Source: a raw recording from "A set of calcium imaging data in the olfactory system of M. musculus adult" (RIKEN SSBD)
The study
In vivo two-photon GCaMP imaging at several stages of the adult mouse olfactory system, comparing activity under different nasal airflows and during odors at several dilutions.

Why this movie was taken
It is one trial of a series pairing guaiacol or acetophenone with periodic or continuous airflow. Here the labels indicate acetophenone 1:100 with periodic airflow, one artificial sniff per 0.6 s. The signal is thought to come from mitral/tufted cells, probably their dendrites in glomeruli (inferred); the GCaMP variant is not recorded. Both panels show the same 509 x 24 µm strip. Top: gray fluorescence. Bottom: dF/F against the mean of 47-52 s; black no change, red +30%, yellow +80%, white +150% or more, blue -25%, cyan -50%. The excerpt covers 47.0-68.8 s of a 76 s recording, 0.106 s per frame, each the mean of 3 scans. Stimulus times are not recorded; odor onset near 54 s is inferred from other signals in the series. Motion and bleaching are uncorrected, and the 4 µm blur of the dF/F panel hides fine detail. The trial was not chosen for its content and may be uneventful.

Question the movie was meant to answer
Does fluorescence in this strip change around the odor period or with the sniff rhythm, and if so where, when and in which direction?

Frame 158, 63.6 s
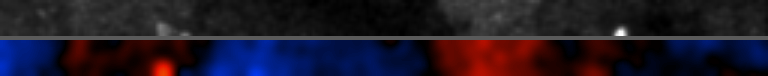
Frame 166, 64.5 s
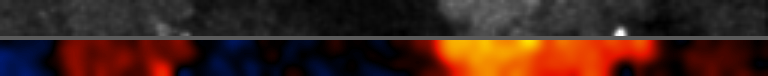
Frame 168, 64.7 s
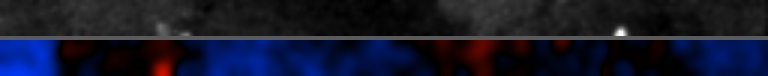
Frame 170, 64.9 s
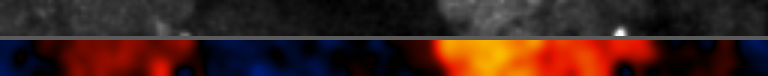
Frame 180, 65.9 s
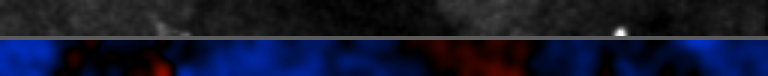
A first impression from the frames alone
After the odor, one glomerular patch builds over several sniffs to a high response to air pulses and holds it. Seen: before odor the patch peaks about 15-18% above its mean on each pulse. After the missed pulse it answers the first resumed pulse weakly (about 16% below its mean), then peaks at about 31%, 48% and 59%, and at about 65-75% from 64.4 s to 68.6 s without clear fading. The excess stops at glomerulus-like borders while other neuropil pulses at about its pre-odor size. The stepwise growth is unlike a single odor-off burst. Inference: facilitation of the sensory input, reduced inhibition, a changed air pulse acting on a pressure-sensitive glomerulus, or trace odor. Trace odor deserves weight because this patch is among the first to respond at 54.5 s and leads each odor sniff, as a high-affinity glomerulus might; a low residual concentration could then drive it alone. Earlier series comparisons found the effect after guaiacol with pulsed air but not with continuous air, which argues against residue alone unless continuous air flushes it faster.

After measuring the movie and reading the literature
One glomerulus answers air more after odor
In all four pulsed-air trials examined, one patch of the mouse olfactory bulb, probably one glomerulus, answered each air puff about 1.5 to 1.7 times as strongly after odor as before, from the second resumed puff to the end of the clip, while three other patches did not; the cause, including traces of odor, is untested.

The cause of this effect could not be tested: the files hold no odor, pressure or valve record and no odorless valve-switch trial. What is seen is firm.

Before odor, the patches of this strip pulse with each artificial sniff. After about six seconds of odor and one missed pulse, the patch right of the dim gap builds to peaks of about 0.65 dF/F, against 0.10-0.19 before. In each of four periodic trials, 11 of 11 cycles after odor exceed the largest cycle before it. Sniff amplitude rises 1.47-1.71-fold in the patch and is 0.55-1.10-fold in three other patches. The two halves build together and the change has steep borders. Growth over several sniffs, with a nearly absent first response, occurs in the 2 acetophenone trials; after guaiacol the patch answers the first pulse and is near plateau by the second.

Could processing create this? Three-scan averaging, smoothing and color decoding blur timing but act alike before and after odor; the post/pre ratio does not depend on the unsubtracted offset. Motion is at most 0.5 um. The 24 um strip cannot show the rest of the glomerulus, and the excerpt ends at 68.8 s, so "holds" means at least 7 s.

Trace odor is the main rival. In 2 of 2 acetophenone trials the enlarged pulses have air timing: at equal amplitude, odor-period peaks come 76-83 ms early and post-odor peaks within 10 ms of prediction. Plateaus are similar for two odors that drove the patch differently. Against my reading, guaiacol post-odor peaks are 0-40 ms late depending on reference, guaiacol plateaus decline slightly, the mean level is raised, and this patch is among the first to respond to odor; weak odor could do all of that. All patches also shift 28-68 ms earlier, from clock error or a changed pulse. The 2 continuous-flow guaiacol trials return to within 0.03 of baseline, but have no air pulses and cannot test the gain.

I put a neural gain change at about 45%, trace odor 33%, a delivery change 17%; these weights are inference. Release by depressed neighbors fits poorly, since the left neighbor is raised after one odor and lowered after the other. The nearest paper opened (PMC13116878) describes glomerulus-specific airflow activity; the increase after odor is what remains new. PMC4585128 finds the opposite sign for odor responses. The likely source paper was unreadable and may plot these trials. Claims extend to one patch, two trials per odor, apparently one animal.

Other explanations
Trace odor in line, nose or mucus, about 33%. For: P1 is among the first to rise at odor onset and may be most sensitive; mean level rises; guaiacol declines slightly and its peaks come 0-40 ms late. Against: 2 of 2 acetophenone trials have air-like timing at matched amplitude; flat plateau after acetophenone; near-equal plateaus for two odors at different dilutions; late tonic level at most +0.03 under continuous guaiacol flow. Faster flushing or adaptation there, or longer latency at low dose, would weaken these points.
Changed air pulse or valve path after odor, including a contaminated blank line, about 17%. For: a missed pulse marks a valve event; P1 has the largest pre-odor air response in dF/F; all patches shift 28-68 ms earlier from before to after odor, which clock error or a changed pulse could give. Against: three other air-responsive patches are unchanged or smaller in 4 of 4 trials.
Release from lateral inhibition, a sub-case of the neural reading, weak. For: neighbor pulses shrink (left 0.55-0.81). Against: left-patch level is raised after acetophenone (peaks 0.08-0.28) and lowered after guaiacol (-0.24 to 0.00), yet P1 gains in both.
Imaging artefact, <5%: see artefact measurements.

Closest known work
Nearest opened: PMC13116878, airflow-driven activity that differs by glomerulus, citing airflow responses in about half of glomeruli at sensory axons and 80% by mitral dendrites. Same kind of air-driven signal; its passages read show no increase after brief odor. What is left as new is only that increase, in one patch.
Others opened: PMC4585128, reduced odor responses for minutes after 30 s odor, peripheral; opposite direction, tested with odor not air. PMC8059884, glutamate input facilitating over inhalations during odor; here growth is after odor. PMC3610170, apparent offset responses from sniff bursts; here air is paced and one patch changes. PMC3578271, transient OFF responses of juxtaglomerular cells. PMC6397952, mitral/tufted cells signaling concentration decrements. PMC7378796, sniff-locking and calcium delay. PMC8127944, offset periods excluded. Only passages were read. Not open: PMC4299258 (Connelly 2015, receptor mechanosensitivity).

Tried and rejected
Motion: measured, at most 0.5 um in periodic trials. Global gain, bleaching or stronger air: three other patches at 0.55-1.10. Display clipping: P1 peaks stay below the 1.5 limit in periodic trials. Single odor-off burst: 11 of 11 cycles enlarged. Tonic rebound: at most +0.03 in continuous trials. Odor-like early timing after odor: absent in 4 of 4 trials, but guaiacol peaks are late rather than air-matched. Undershoot recovery alone: cannot give a plateau above pre-odor. My earlier statement that the first resumed pulse is missing and normal in the control was true for acetophenone only and has been narrowed.

